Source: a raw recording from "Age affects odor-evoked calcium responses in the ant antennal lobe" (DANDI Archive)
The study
The authors image odour-evoked calcium signals in the antennal lobe of living clonal raider ants (Ooceraea biroi) and ask whether odour coding differs between young, nurse-like ants (about two weeks) and older, forager-like ants (about two months). Ants receive five general odorants, two alarm pheromones or paraffin oil solvent, with odorants at 3% or 48%.

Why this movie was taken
It is one trial of many, not chosen for what it shows and possibly uneventful. A 15-day-old worker (clonal line B) gets 3% isopropanol, triggered from 2.4 to 7.4 s. GCaMP6s (brighter when calcium rises) is in Orco-positive olfactory sensory axons in the glomeruli. Right lobe, two-photon; up is lateral, right anterior, though the picture may be rotated or mirrored. Top: mean of 4 planes, 25-70 µm deep; bottom: mean of 4 planes, 85-130 µm. Left: fluorescence; right: dF/F against the first 3 volumes (dark grey no change, brighter a rise, black a fall). 40 volumes, 1.21 s apart, 0-47.18 s; 0.385 µm per pixel. Only 8 of 33 planes are used, so some glomeruli are missed. Planes are aligned in x and y only: depth shifts can cause flicker or mottling, and bleaching slow dimming.

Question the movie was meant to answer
Does fluorescence in any part of the lobe change in relation to the odour, and if so where, when and for how long?

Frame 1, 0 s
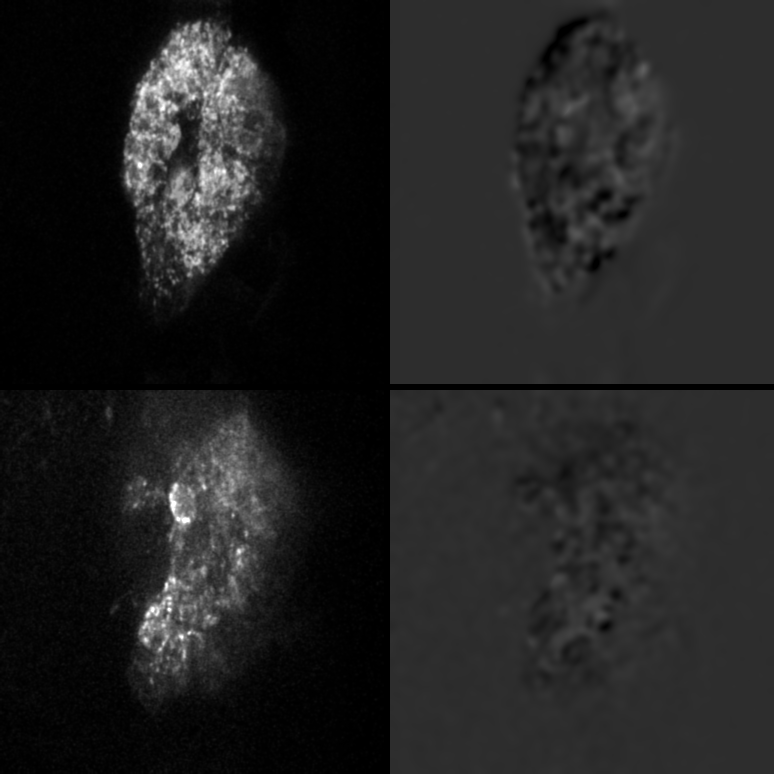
The antennal lobe is the first odour relay in the ant's brain. Olfactory sensory neurons in the antenna generally express one tuned odorant receptor with the co-receptor Orco, forming a cation channel, and in insects generally, axons sharing a receptor converge on one glomerulus. There they synapse onto projection neurons and local interneurons, so an odour becomes a spatial pattern of active glomeruli; clonal raider ants have roughly 500. GCaMP6s here sits in the sensory axons, so it reports calcium entering their terminals, the input to the lobe rather than its output. The trial asks which terminals, if any, a low dose of isopropanol recruits in a young worker, and for how long.

At this moment the odour is still 2.4 s away and the terminals are at rest. Their resting fluorescence shows tightly packed glomeruli in the shallow planes, around a dark core probably made of neurites without sensory terminals. Deeper, labelling is sparser, with one compact, bright-rimmed glomerulus at the lobe's edge and another bright cluster farther along. The dF/F shows only fine mottling, with rises and falls side by side and no whole glomerulus lit; slight tissue movement explains this better than activity, especially as this volume belongs to its own baseline.

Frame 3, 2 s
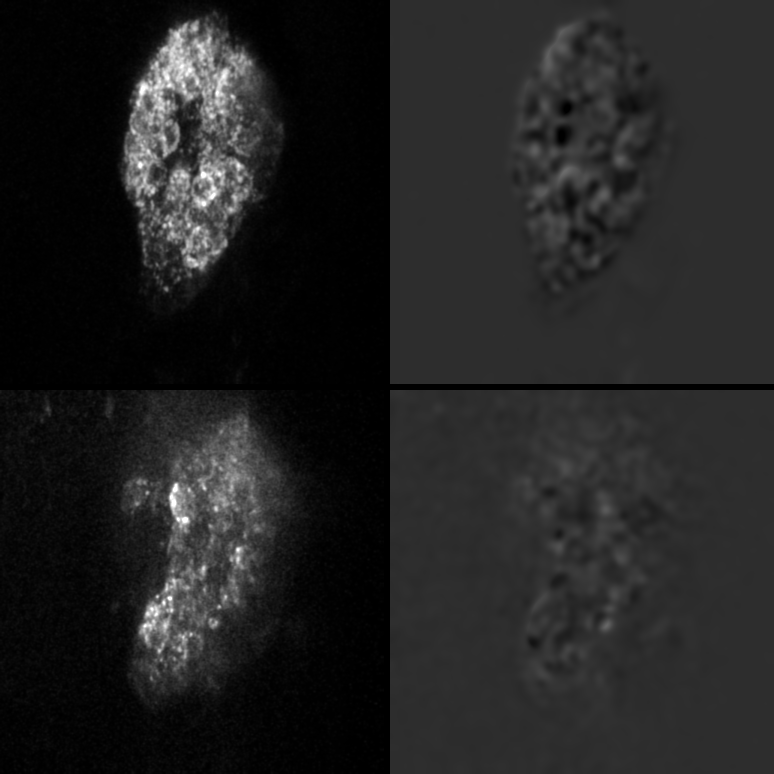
The sensory terminals still give no sign of an odour response. The valve is only now being triggered, and isopropanol probably has yet to reach the antenna. What has changed is the slice of tissue in view: several shallow glomeruli that looked like even granular patches until about 1 s now appear as bright rims around dimmer centres, while the compact deep glomerulus keeps its outline and bright edge. The brain has probably shifted slightly in depth, perhaps through muscle or gut movement, so the shallow planes now cut through glomeruli at a different level.

The rims suggest how the input is arranged. In honeybees, most sensory axon branches end in a glomerulus's outer region [PMC4148592], leaving the core mainly to other neurites; the same layout would explain these rings. The dF/F pairs rises with falls on a sub-glomerular scale, including two dark spots beside the core, as displacement would produce. Because this volume also belongs to the baseline, later small changes need to outlast such shifts to count as activity.

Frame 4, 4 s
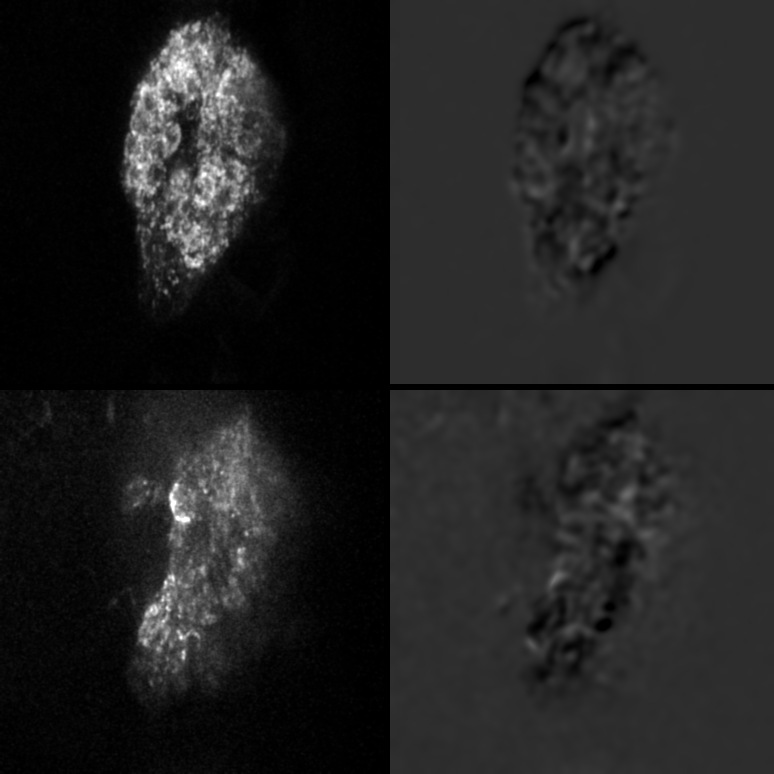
The odour valve has been open for about a second, yet no glomerulus shows a clear rise in terminal calcium. A receptor-specific response should lift a whole glomerulus and leave its neighbours unchanged; instead the dF/F shows rises and falls interleaved within glomeruli, with dark bands along the lobe's margins. That pattern fits tissue moving again. The shallow rims have softened towards granular patches, while a thin, curved process in the deep bright cluster, probably a stretch of sensory axon already visible at 0 s, stands out more clearly. The mottling has strengthened in the deep planes but not in the shallow ones, partly because this is the first volume outside its own baseline.

The silence is not yet informative. Isopropanol may still be reaching the antenna, and GCaMP6s needs a fraction of a second to brighten. A weak response to this low dose could also be hidden by the movement or lie in an unsampled plane.

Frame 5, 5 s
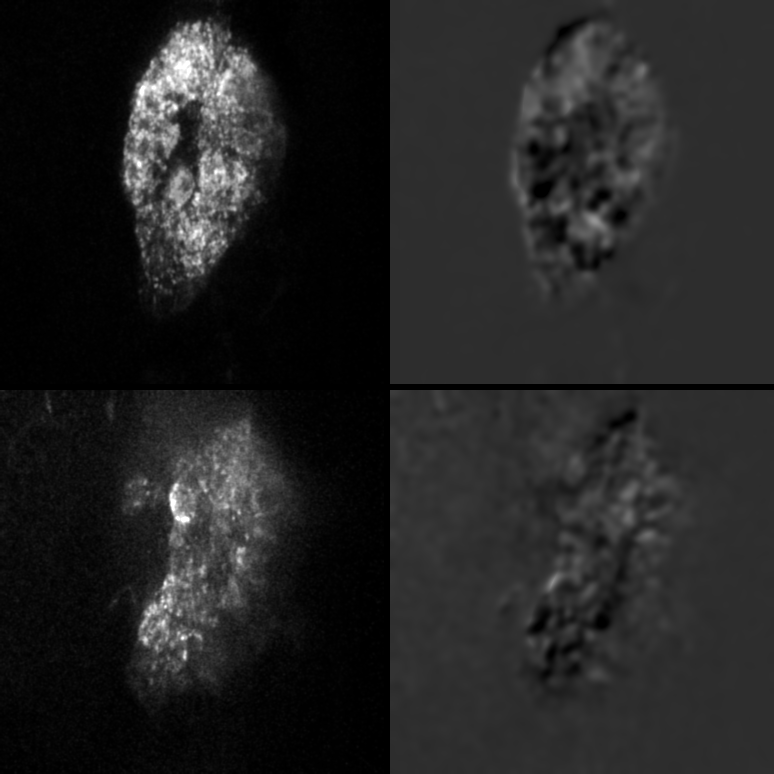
Sensory terminals near the lateral end of the shallow lobe now start to brighten, and movement alone does not explain it. The brain has certainly shifted: a rounded glomerulus stands out at the medial end of the dark core, and the rimmed glomeruli beside the core have blurred into granular patches, much as they looked at 0 s. The lobe is therefore back near a depth it occupied before the odour, and at that depth the lateral terminals are about 23% brighter than they were then. About 2.4 s after the valve opened, this is a plausible first sign that isopropanol has reached the antenna and is exciting a few receptor types.

The response is not yet cleanly separated from displacement. The rise spreads across the lateral end and along the margins, dark spots have deepened around the core, and a bright medial patch is hemmed in by falls, as displaced tissue would be. Input to the lateral terminals should persist when the brain shifts again. The deep terminals changed little, with no new glomerulus lit.

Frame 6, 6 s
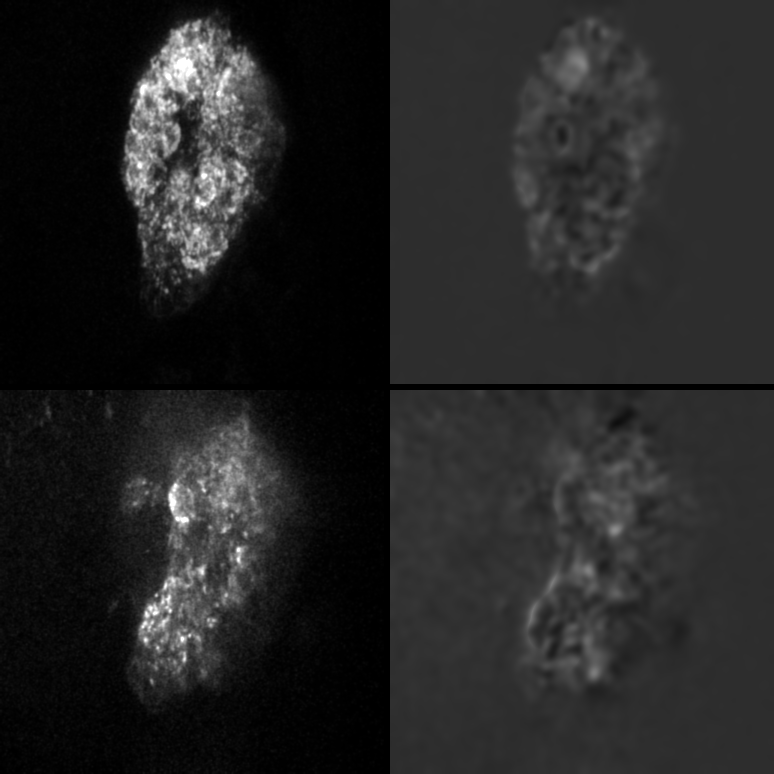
One glomerulus near the lateral end of the shallow lobe is probably receiving odour-evoked input. Its terminals hold about 30% above baseline for a second volume, in a compact, rounded patch some 13 µm across, roughly one glomerulus, and the same spot is brighter in the raw fluorescence. Meanwhile the brain has slipped to another depth: rims have returned beside the core, the broader lateral rise has contracted around this patch, and most dark spots around the core have cleared. A rise that keeps its place and strength while the surrounding anatomy changes is better explained by calcium than by displacement.

About 3.6 s after the valve opened, one selectively lit glomerulus is what a few receptors driven by isopropanol would produce.

The lobe as a whole is also 8-10% brighter, which could be weak input to many glomeruli or brighter tissue in the sampled planes. In the deep lateral half, a diffuse rise contains a small focus about 35% above baseline. That could be input too, but the thin bright line along the edge of the bright cluster marks displaced tissue.

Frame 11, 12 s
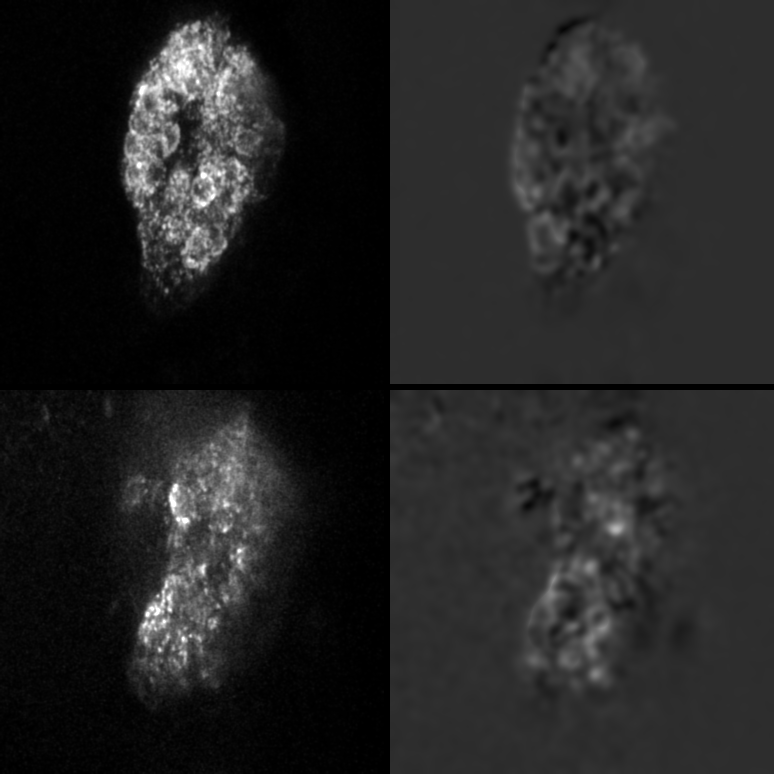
The lateral shallow glomerulus stays active for the rest of the odour and then winds down. Its terminals are still about 28% above baseline at 7 s and 23% just after the valve closed, fall to 12% by 10 s, and remain near 15% at 12 s. Onset during the odour, a hold through it and a decline afterwards is the course expected of driven sensory terminals, with lingering vapour and slow GCaMP6s decay stretching the tail. Movement sharpened the drop near 10 s, when a dark crescent opened at the lateral tip. In another trial of this ant with the same dose, the corresponding patch brightens at the same time; in its trial with the alarm pheromone 4-methyl-3-heptanol it does not. Isopropanol is therefore the likely cause.

A small deep lateral focus behaves differently. It keeps climbing after the valve closes, to nearly 60% at about 11 s, and is still above 50% at 12 s. Slow or lingering input is possible, but a small rounded profile with a sharp punctum has appeared there in the raw fluorescence, so a depth shift may supply much of the rise.

Rimmed glomeruli reappeared in the shallow planes, and paired rises and falls edging the lobe around 10-11 s have partly eased.

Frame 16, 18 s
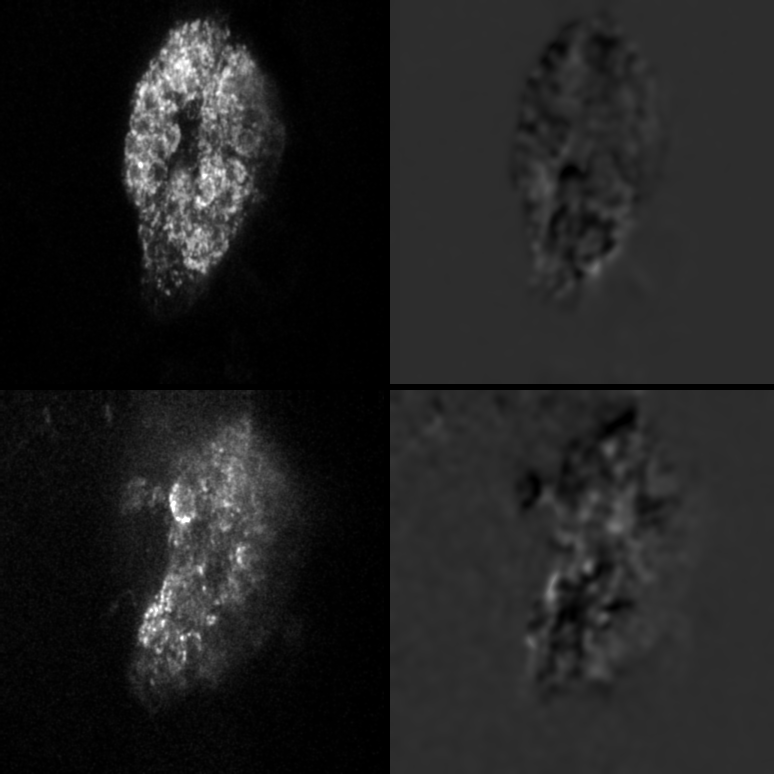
The lateral shallow glomerulus has come back to rest: its terminals drifted from 15% above baseline at 12 s, through about 7-11%, to within a percent or two of baseline at 18 s, nearly 11 s after the valve closed. Vapour lingering at the antenna, slow receptor recovery or calcium clearance could each set that pace; the recording cannot separate them.

The deep lateral focus is declining too, from about 54% at 13 s to 40% at 17 s, with a dip between, and then steps down to 27% at 18 s. The slow decline would suit fading input, but the step comes with a change across the whole lobe: shallow rims blurred towards granular patches, and much of the medial bright cluster swung from mixed rises to a fall. The brain probably slipped to another depth, so displacement accounts for at least the step.

The sudden fall in the medial cluster is not evidence of inhibition either, since bright edges remain beside the dark areas.

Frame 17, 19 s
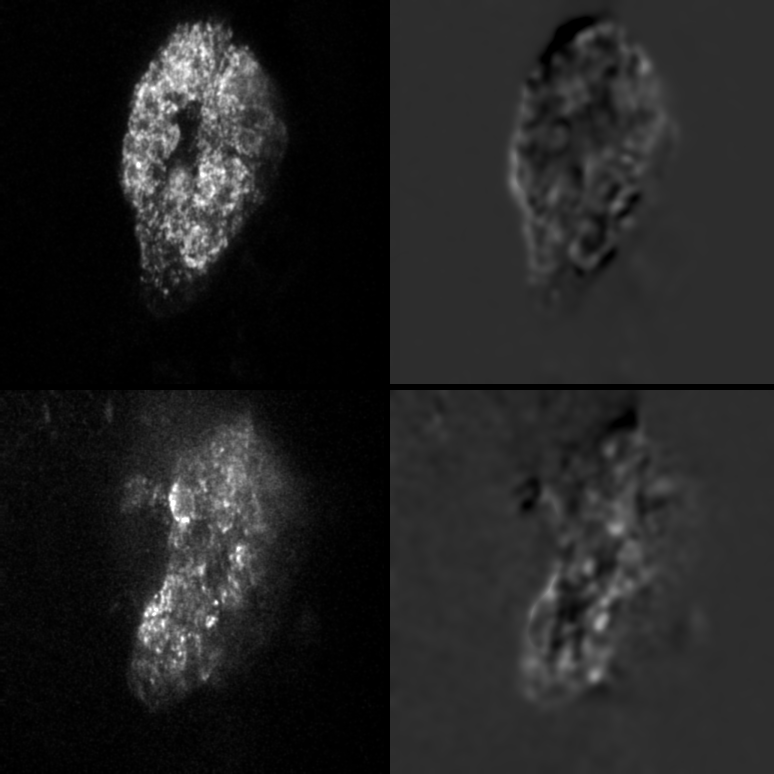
The brain has moved again, this time partly sideways or by changing shape, and no terminals show new odour input, now about 12 s after the valve closed. In the shallow lobe a black crescent opens at the lateral tip while thin bright rims run along both long margins, as they would if the lobe's outline had shifted or it had shortened and widened slightly. Calcium entering terminals would fill glomeruli, not trace the edge of the lobe. The glomerulus that responded near the lateral end stays near or just below baseline.

Deeper, much of the medial bright cluster's fall at 18 s has reversed within one volume into mixed rises and falls, which strengthens the case against inhibition. Its brightest new spots look smaller than a glomerulus and coincide with puncta now sharper in the raw fluorescence, probably axon terminals carried into the sampled planes. The deep lateral focus also rebounds to about 42% above baseline, its level before the step at 18 s, but this comes with the whole-lobe movement, so it adds no support for lingering isopropanol input.

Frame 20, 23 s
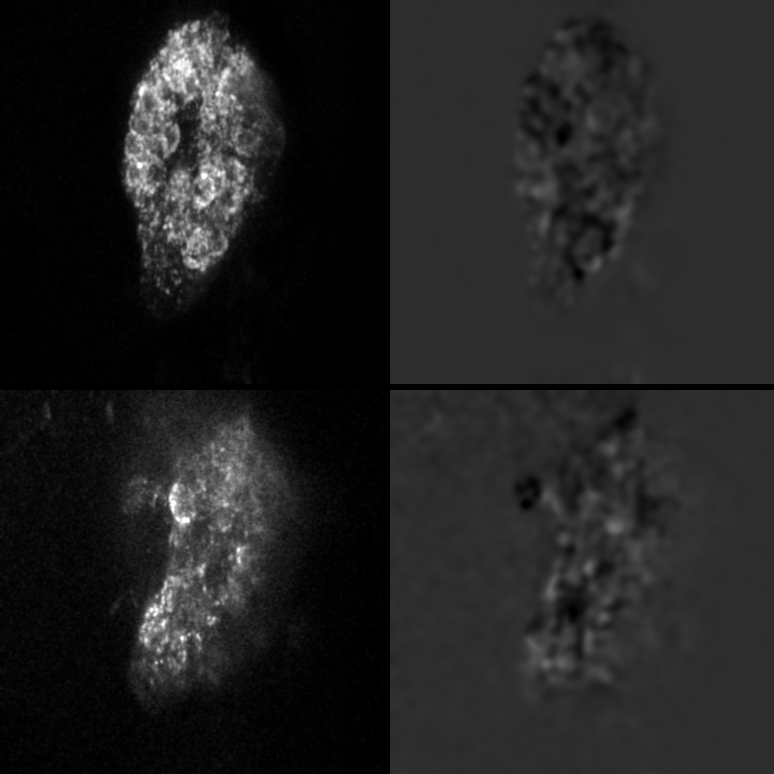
The lobe receives no further odour-locked input, now about 16 s after the valve closed; the lateral shallow glomerulus stays within about 5% of baseline, and the remaining changes mostly follow the movement of the brain. The dark crescent at the shallow lateral tip vanishes by 21 s, returns at 22 s and is gone again at 23 s, a back-and-forth that might come from body or gut movement. By 23 s the shallow glomeruli beside the core again show rims around dimmer centres, and the dF/F there turns mostly to small falls. That is the same anatomical change seen earlier, so it is not evidence of inhibited terminals.

The puncta-sized rises in the deep medial cluster largely fade. The deep lateral focus keeps its place through all these shifts but declines, from about 42% above baseline at 19 s to 26% at 23 s. A slow ebb of input would do this, as would a lasting depth offset that is gradually reversing. Falls persist alongside it, in the small patch of terminals outside the compact glomerulus and at the lateral tip, which favours the offset.

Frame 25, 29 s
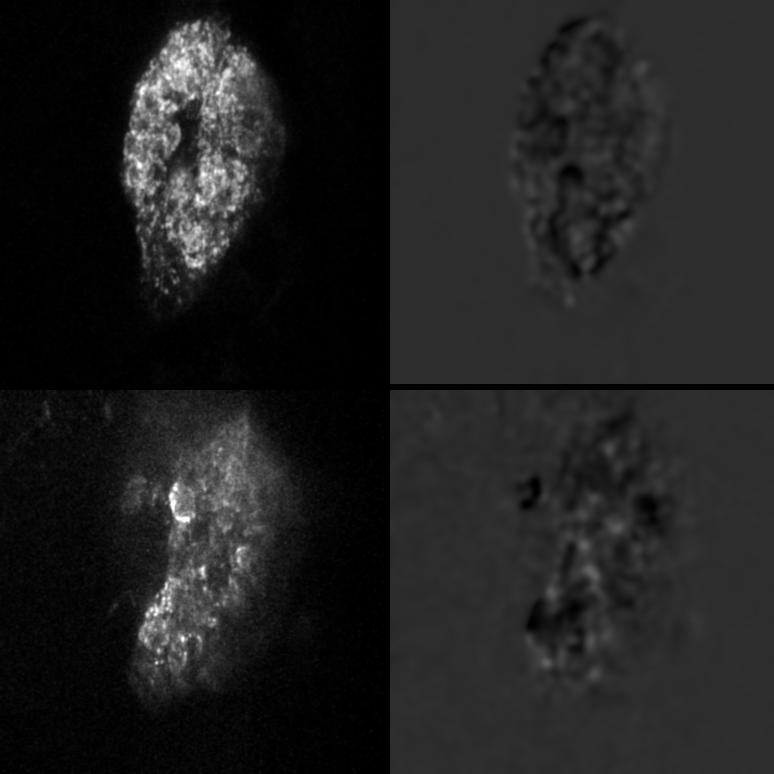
The terminals show no renewed odour-driven input, about 22 s after the valve closed, and the brain has slipped in depth once more. The shallow glomeruli keep their rims until about 25 s, then blur into granular patches by 29 s, while the dF/F turns to falls along the lateral tip and around the medial end of the core. In the deep medial cluster, a fall spreads to the lobe's edge by 29 s. Blurred rims also accompanied a fall in this cluster at 18 s; their recurrence together, with no new odour, strengthens the case for displacement over inhibition.

A slight, widespread deep rise at 24 s is gone by the next volume, too brief and too broad to suggest receptor-specific input. The deep lateral focus remains but is fainter, about 16% above baseline, while a fall persists on the adjacent deep margin. Bleaching may add to the general dimming, but it would not produce such local, reversing changes.

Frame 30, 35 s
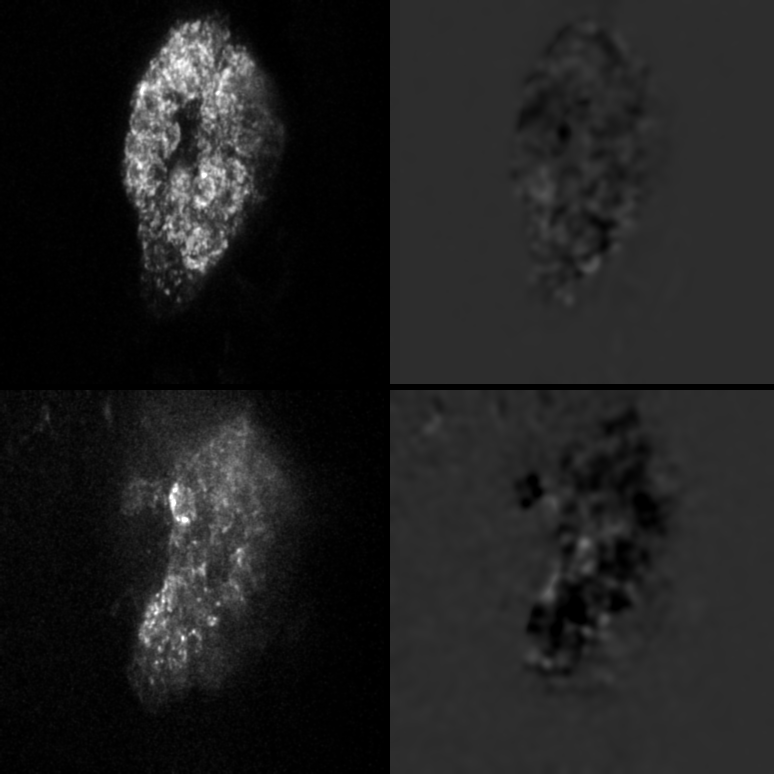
The sensory terminals show no renewed odour-driven input, nearly 28 s after the valve closed; the deep lobe instead loses fluorescence more widely. Its average sinks gradually to about 10% below baseline, with the strongest falls in the medial cluster and along the anterior side, and much of the lateral half follows. Small rises persist between these areas, while the deep lateral focus has nearly disappeared, within about 5% of baseline.

Two causes probably add together. The average loss builds up over many seconds, and the deep lobe dims comparably in this ant's alarm-pheromone trial and its other isopropanol trial, so bleaching or slow drift is likely and the odour is not needed. Changing depth or tilt would explain the patchiness: ring-like outlines in the medial cluster give way to separate puncta, and a rounded profile on the anterior side fades. Shallow glomeruli near the medial end of the core regain rims while the deep fall grows, so the link I drew at 29 s between blurred rims and deep falls does not hold. A slow drop in resting calcium cannot be excluded, but nothing ties it to isopropanol.

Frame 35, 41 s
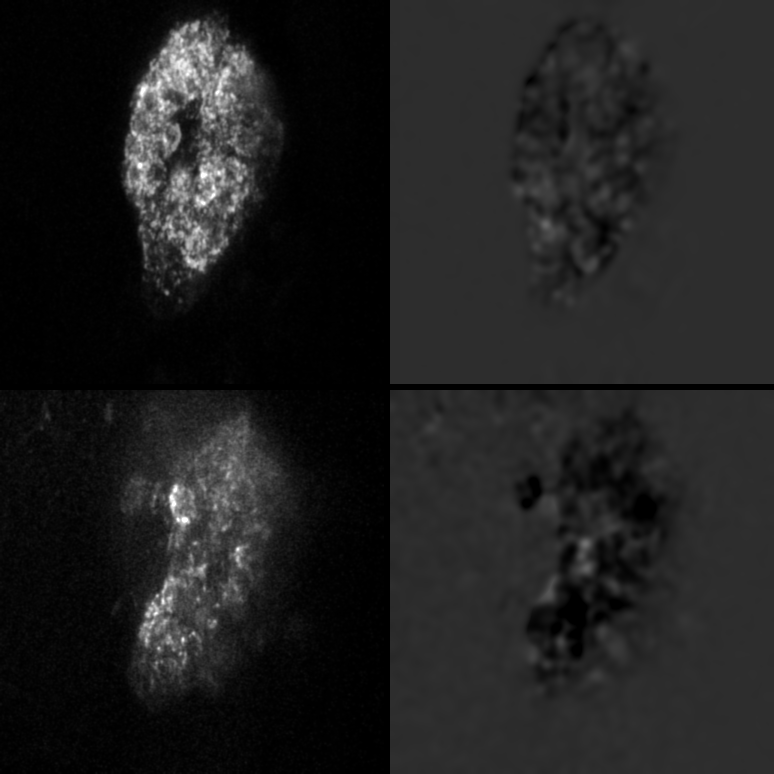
The lobe shows no late odour response almost 34 s after the valve closed; its terminals look much as they did at 35 s, with movement still the main source of change. In the shallow lobe, a thin fall traces the lateral and posterior margins at 38 s and largely clears over the next two volumes. Terminals in the posterior, medial half then brighten at 40 s, but the rise covers more than one glomerulus and shrinks to a small spot by 41 s. GCaMP6s in strongly driven terminals would probably fade more slowly, so a brief tilt or depth shift fits better.

The deep fall persists along the anterior side, in the medial cluster and in the small patch beside the compact glomerulus, while its edges fluctuate. The cluster's separate puncta merge into a finer mesh by 41 s, so different terminals are probably in view. A lasting depth offset plus bleaching explains this better than inhibition, though a slow fall in resting calcium remains possible.

